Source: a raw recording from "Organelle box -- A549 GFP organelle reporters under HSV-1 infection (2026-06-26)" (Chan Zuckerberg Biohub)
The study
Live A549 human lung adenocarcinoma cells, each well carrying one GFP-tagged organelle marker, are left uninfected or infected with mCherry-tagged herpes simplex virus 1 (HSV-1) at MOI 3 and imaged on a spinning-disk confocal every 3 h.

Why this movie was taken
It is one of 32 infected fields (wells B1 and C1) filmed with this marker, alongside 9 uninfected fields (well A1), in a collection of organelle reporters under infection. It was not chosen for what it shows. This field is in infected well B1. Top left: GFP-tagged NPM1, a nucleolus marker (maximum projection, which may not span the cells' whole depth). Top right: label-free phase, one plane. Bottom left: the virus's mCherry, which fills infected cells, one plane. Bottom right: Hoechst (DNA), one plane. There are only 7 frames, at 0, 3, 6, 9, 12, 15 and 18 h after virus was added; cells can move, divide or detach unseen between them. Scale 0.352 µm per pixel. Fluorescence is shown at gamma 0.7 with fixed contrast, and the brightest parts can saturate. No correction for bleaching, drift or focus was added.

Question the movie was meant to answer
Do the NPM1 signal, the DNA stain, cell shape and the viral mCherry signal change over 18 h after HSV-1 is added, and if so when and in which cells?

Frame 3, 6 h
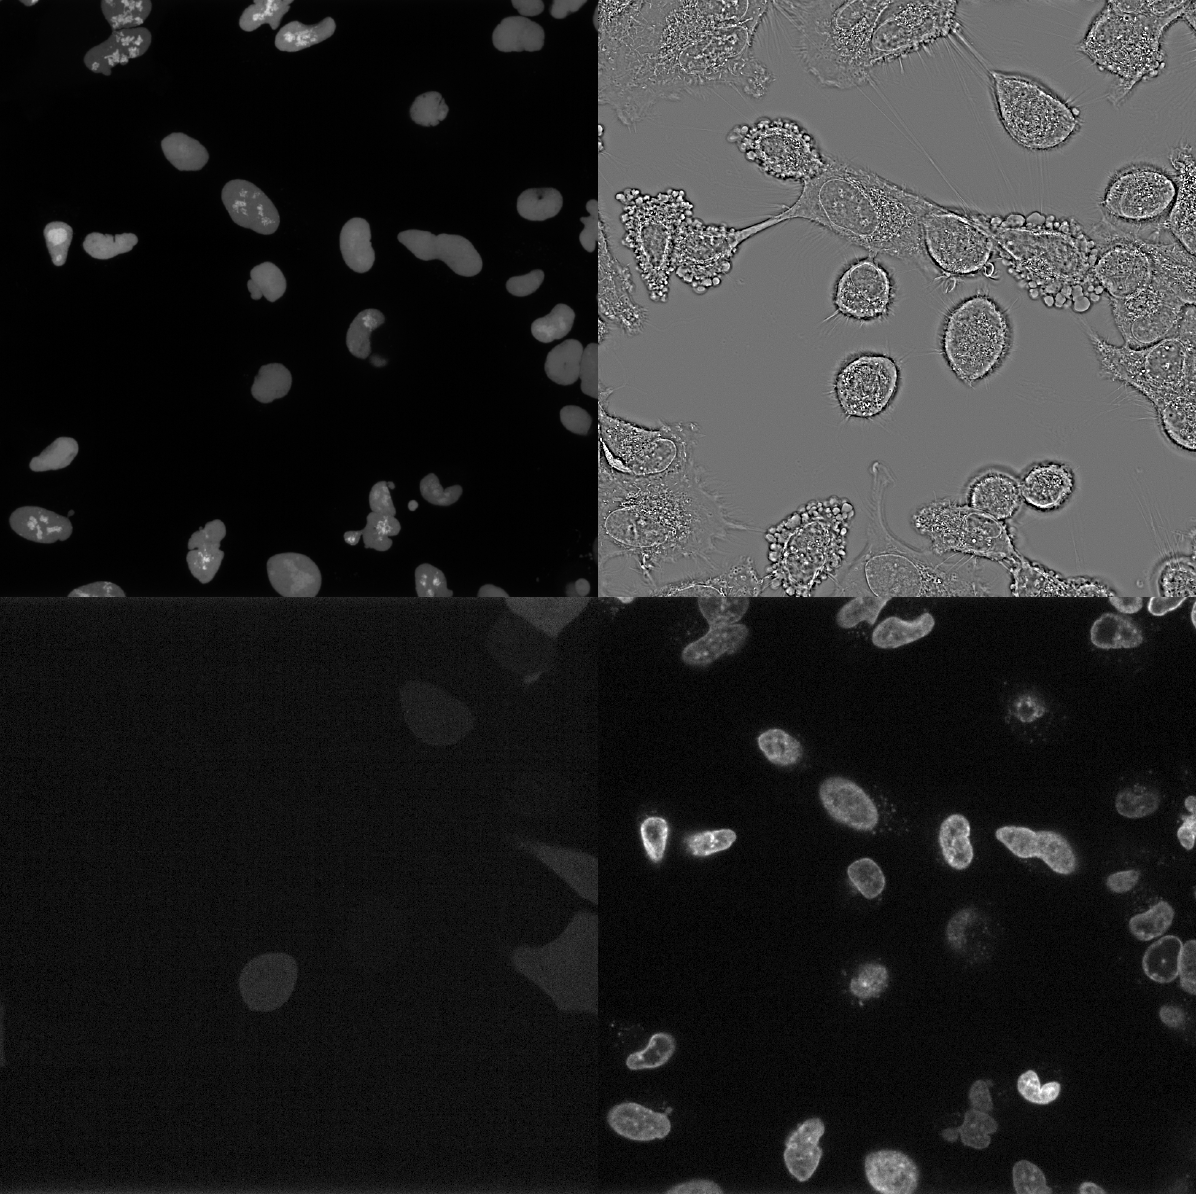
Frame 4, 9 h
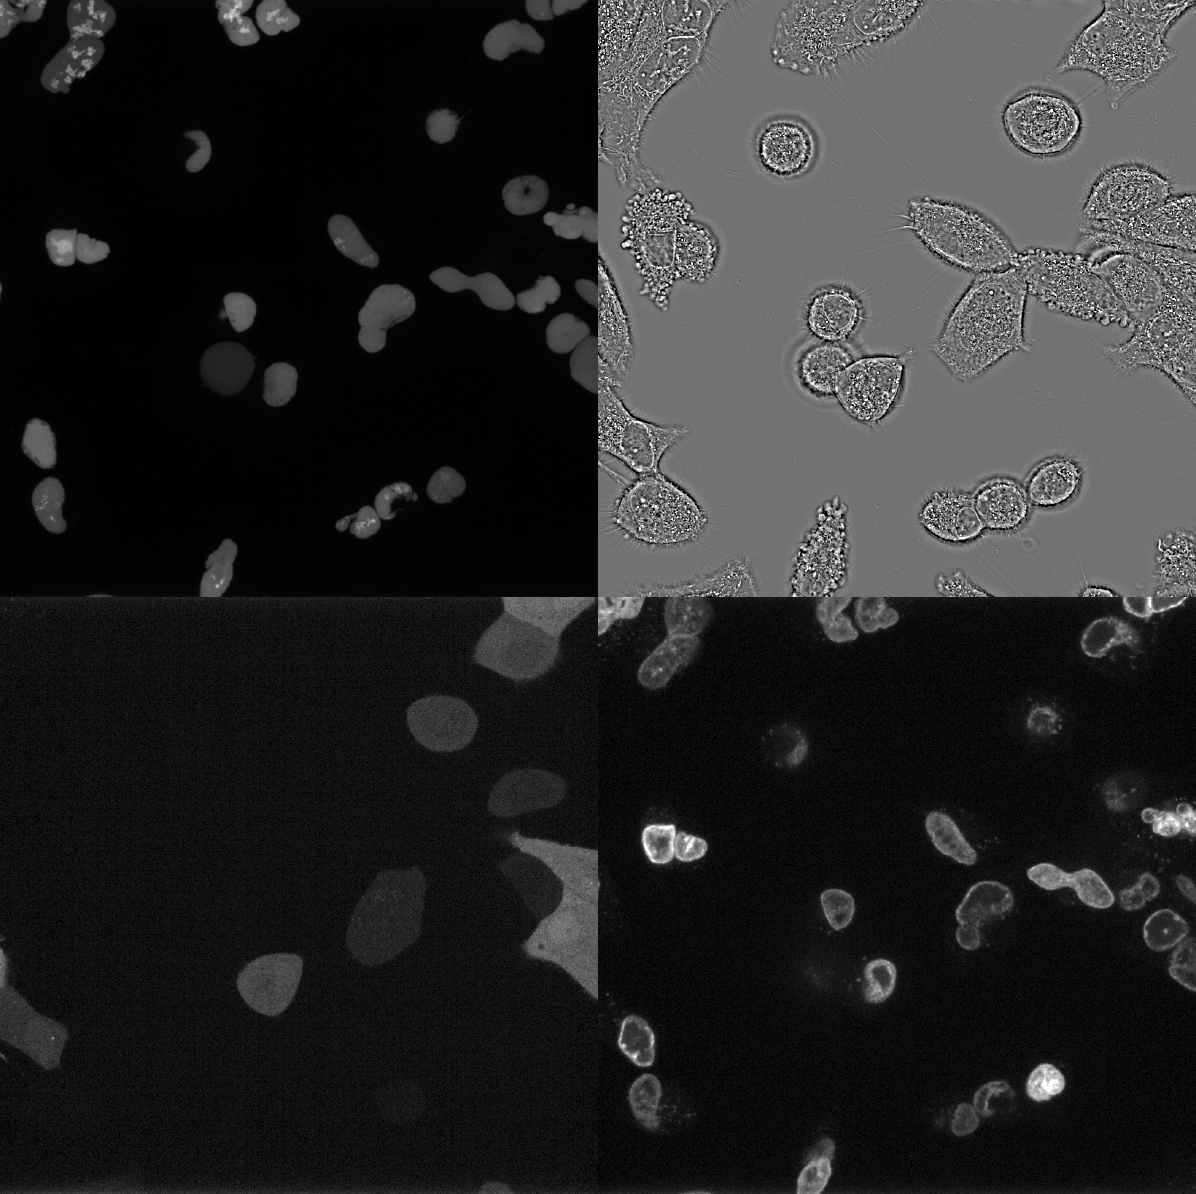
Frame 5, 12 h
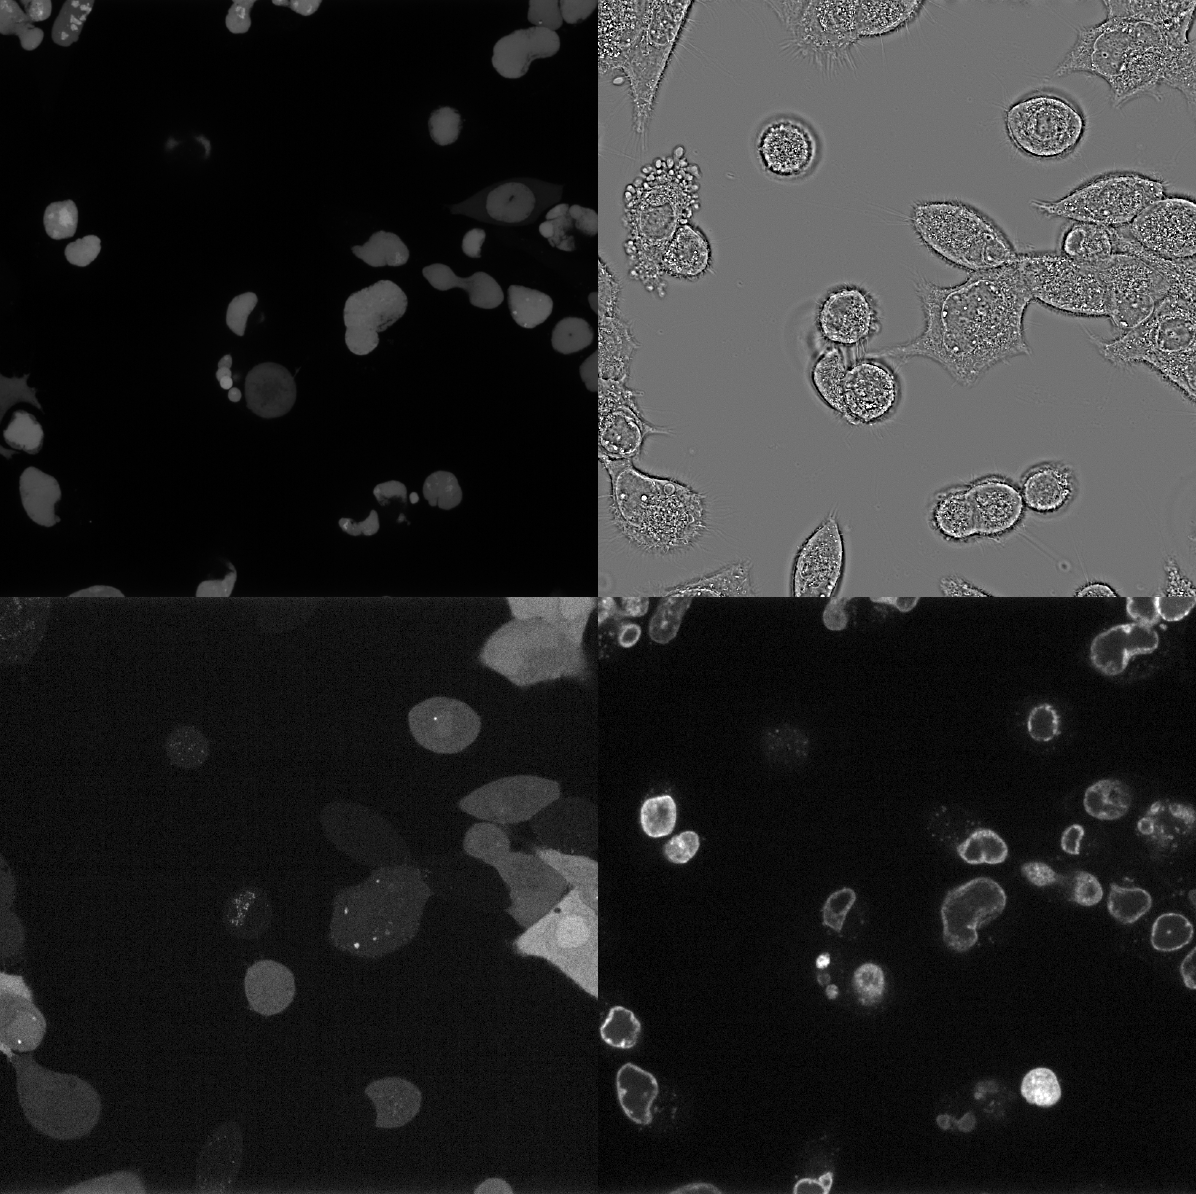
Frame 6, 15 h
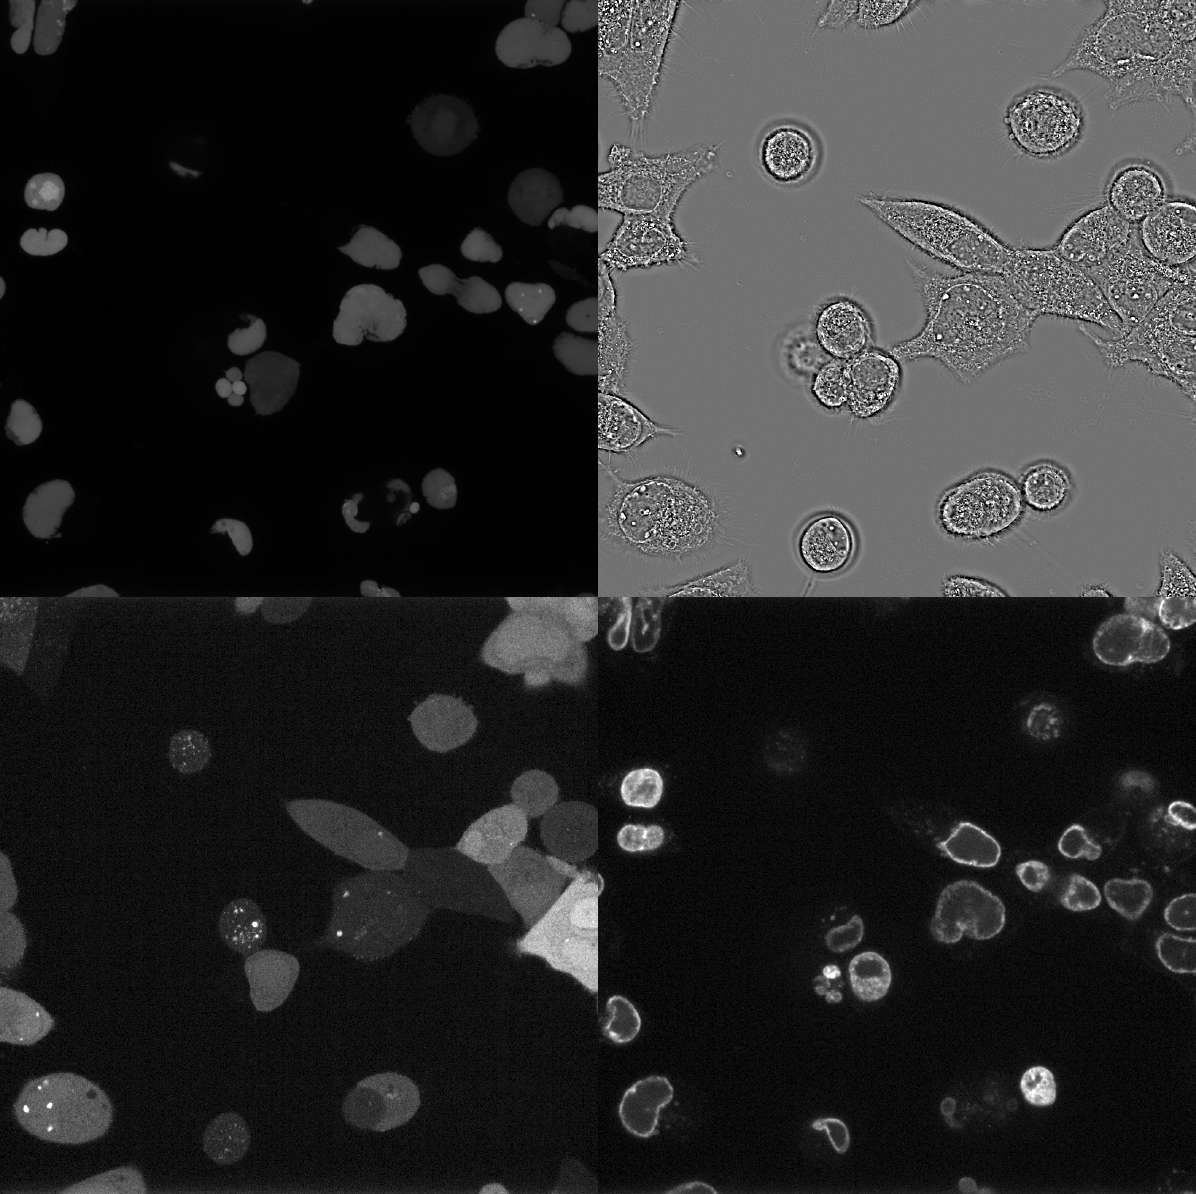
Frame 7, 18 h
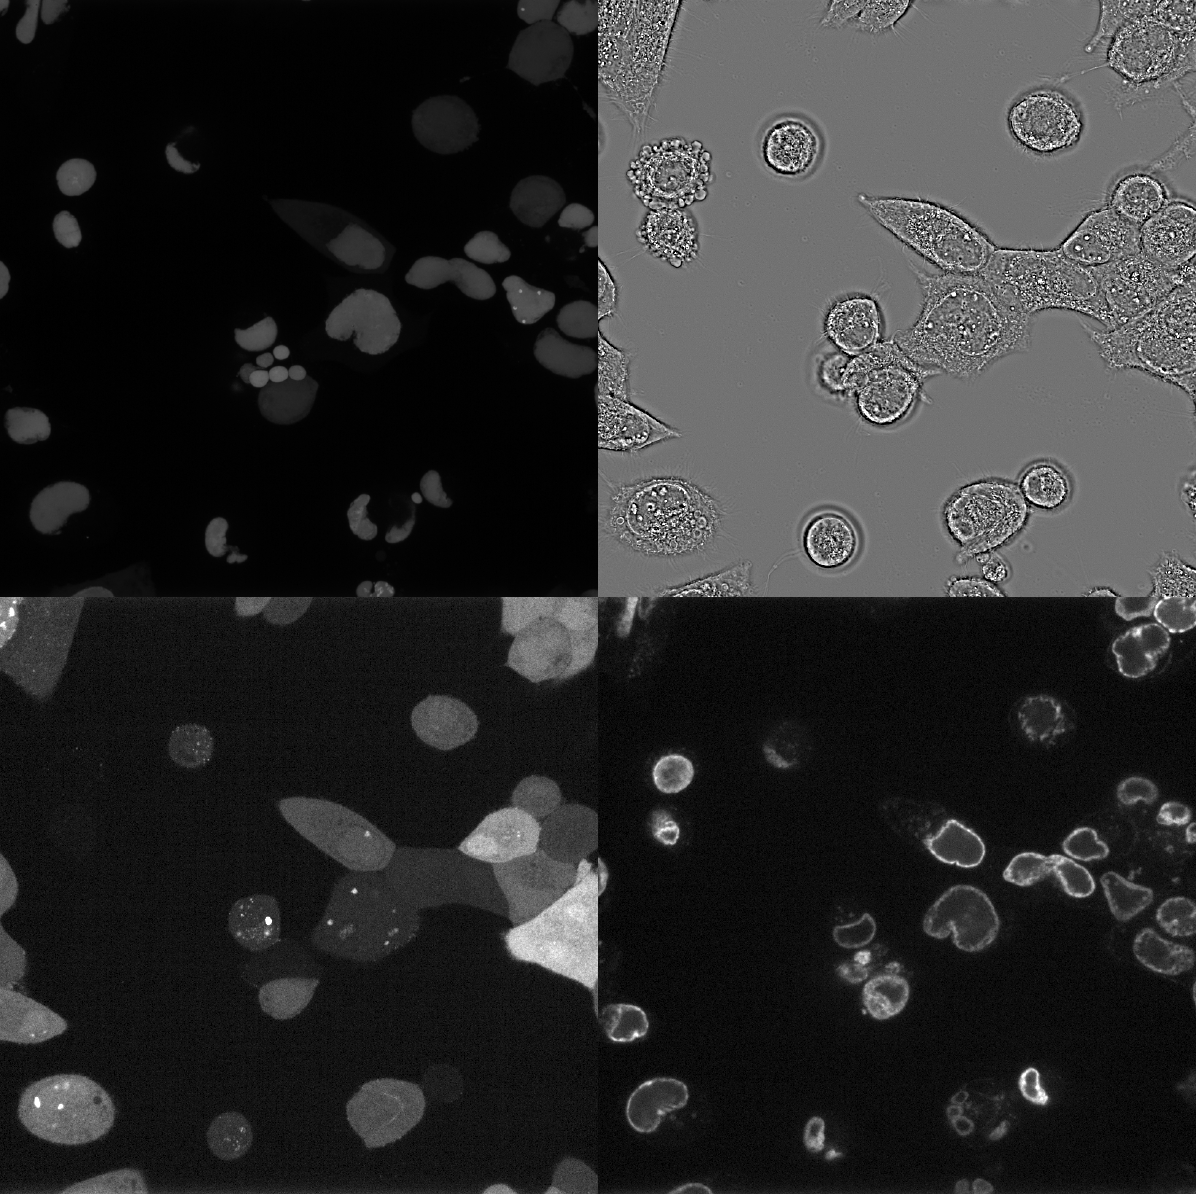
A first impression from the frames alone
NPM1 fills the cytoplasm while the DNA rim still looks unbroken. Seen: in the elongated cell, nuclear NPM1 drops by about a third and dim NPM1 fills the tapered cytoplasm at 18 h, while Hoechst still outlines a continuous hollow rim. Brighter mCherry cells lack cytoplasmic NPM1, which argues against bleed-through. Known: herpesviruses remodel the lamina and nuclear pores, and NPM1 shuttles between nucleus and cytoplasm. Inference: a selective transport change or a permeable envelope precedes chromatin rupture. One-plane Hoechst could miss a local break.

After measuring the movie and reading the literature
Infected nuclei leak protein but keep DNA ring
Late after herpes simplex virus was added, 14 hand-checked lung cells that were not dividing let the normally nuclear protein NPM1 out into the cytoplasm, and in 10 of them the DNA still looked like a closed ring in the single plane filmed.

First, what cannot be tested: these movies hold no inert nuclear reporter, membrane or lamin marker, and frames are 3 h apart. They can show NPM1 leaving the nucleus, not why.

NPM1 does leave. In the elongated cell, cytoplasmic GFP was at background through 15 h and 12.7 at 18 h, while the nucleus fell 36% and the field's median nucleus did not fall. The whole-cell sum dropped about 14%, so the protein mostly moved. The GFP fills the phase and mCherry outline, and the brightest mCherry cytoplasm has almost no GFP. The maximum projection biases sums and makes rounded cells look more uniform, but it does not readily explain cytoplasm that brightens in spread cells.

I then followed cells by eye in four infected movies from two wells. Fourteen non-dividing cells went from nuclear to cytoplasmic NPM1: 10 became near-uniform and 4 were partial. The Hoechst ring looked continuous afterwards in 10 of 14. The remaining four count against a general claim: one patchy (the spindle cell itself), one fragmented, one crumpled, one unclear. These cells were picked, so they give no frequency. The clearest are two spread neighbours in B1_15 reaching near-equal nuclear and cytoplasmic levels before 12 h and before 15 h.

My numerical test of ring closure failed its own check: a visibly fragmented nucleus scored as closed. Closure therefore rests on inspection of one plane and says nothing about the membrane. One counted cell was almost mCherry-negative, so escape is not tied to the viral reporter.

In two uninfected movies, readable diffuse cells were mitotic or just divided. That is a real confounder, and explains some infected cells that I excluded.

Loss of the nuclear barrier, through dilated pores or a small break, is the best explanation, because 10 of 14 cells nearly equalise. The four partial cells weaken it and leave room for a slow leak or an NPM1-specific transport change. The idea that leakage precedes chromatin rupture is unsupported: the longest-followed pair kept its rings, and in another cell both changes appear together.

The archive has no paper. The nearest paper opened shows dilated pores and impaired envelope by electron microscopy in wild-type HSV-1 cells at 12-16 h (PMC6584977). What remains as new is live single-cell escape of a host protein with the chromatin ring retained. The paper on pore gating in HSV cells was not available, so absence from print is not established.

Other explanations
- NPM1-specific transport change (blocked import, more export, or a viral partner) through intact pores: about 22%. For: 4 of 14 partial, rings closed. Against: near-equalisation in 10 of 14. Not excluded.
- Early cell death with a permeable nucleus: about 10% as main cause. For: several cells round up and one nucleus fragments. Against: most are uncondensed with mCherry kept. No death marker.
- Mitosis or early G1: excluded for the 14 counted, each judged from earlier frames and chromatin shape; explains control cells and some infected cells that I left out.
- Bleed-through, bleaching, focus: rejected.
- Maximum projection: can hide cytoplasm over the nucleus, merge overlapping cells and bias sums. It cannot readily create GFP filling the cell outline where there was none 3 h earlier. In rounded cells it makes 'uniform' less certain.

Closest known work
- PMC6584977 (opened), nearest: wild-type HSV-1 in Vero cells at MOI 5; EM and cryo-FESEM show pores dilated up to 400 nm at 16 h, INM disruption and impaired nuclear envelope, partly Us3-dependent. Same: nuclear-barrier damage at similar hours. Left as new: following single live cells, and a host protein leaving while the chromatin ring remains; no such live measurement in the passages read.
- PMC3019417 (opened): HSV-1 redistributes B23/NPM1, needing UL24; no cytoplasmic escape described in this abstract.
- PMC13506004 (passages): envelope breaks with DNA blebs 1-3 h after HSV-1 entry. Earlier, and DNA leaves.
- PMC8673650 (passages): marginated chromatin becomes more permissive to capsids by 12 h; no nuclear leakage in the passages matched.
- PMC5378911 (abstract only): gaps through marginated chromatin late in HSV-1 infection.
- PMC2519620 (tried, not available): nuclear pore composition and gating in HSV-infected cells; possibly the most relevant test, unread.

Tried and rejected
- 'Precedes chromatin rupture': not supported. The B1_15 pair keeps its rings to 18 h, 3-6 h after release; in main (444,124) fragmentation and escape appear in the same frame.
- Rim-gap score as proof of closure: withdrawn. It misses a visibly fragmented nucleus, can pick up neighbouring nuclei, and mis-centred on two cells.
- mCherry nuclear/cytoplasmic ratio: about 1.3-1.4 before and after in the B1_15 pair; uninformative.
- mCherry level as predictor: bright cells are often GFP-negative and one counted cell is nearly mCherry-negative. My earlier 'hours after reporter onset' is dropped.
- 'Always one 3 h step': dropped. The spindle and C1_11 cells had cytoplasmic GFP one frame earlier.
- Automatic diffuse-cell count mixes in lobed, out-of-focus and mitotic cells. Spindle whole-box values at 15-18 h include neighbours.

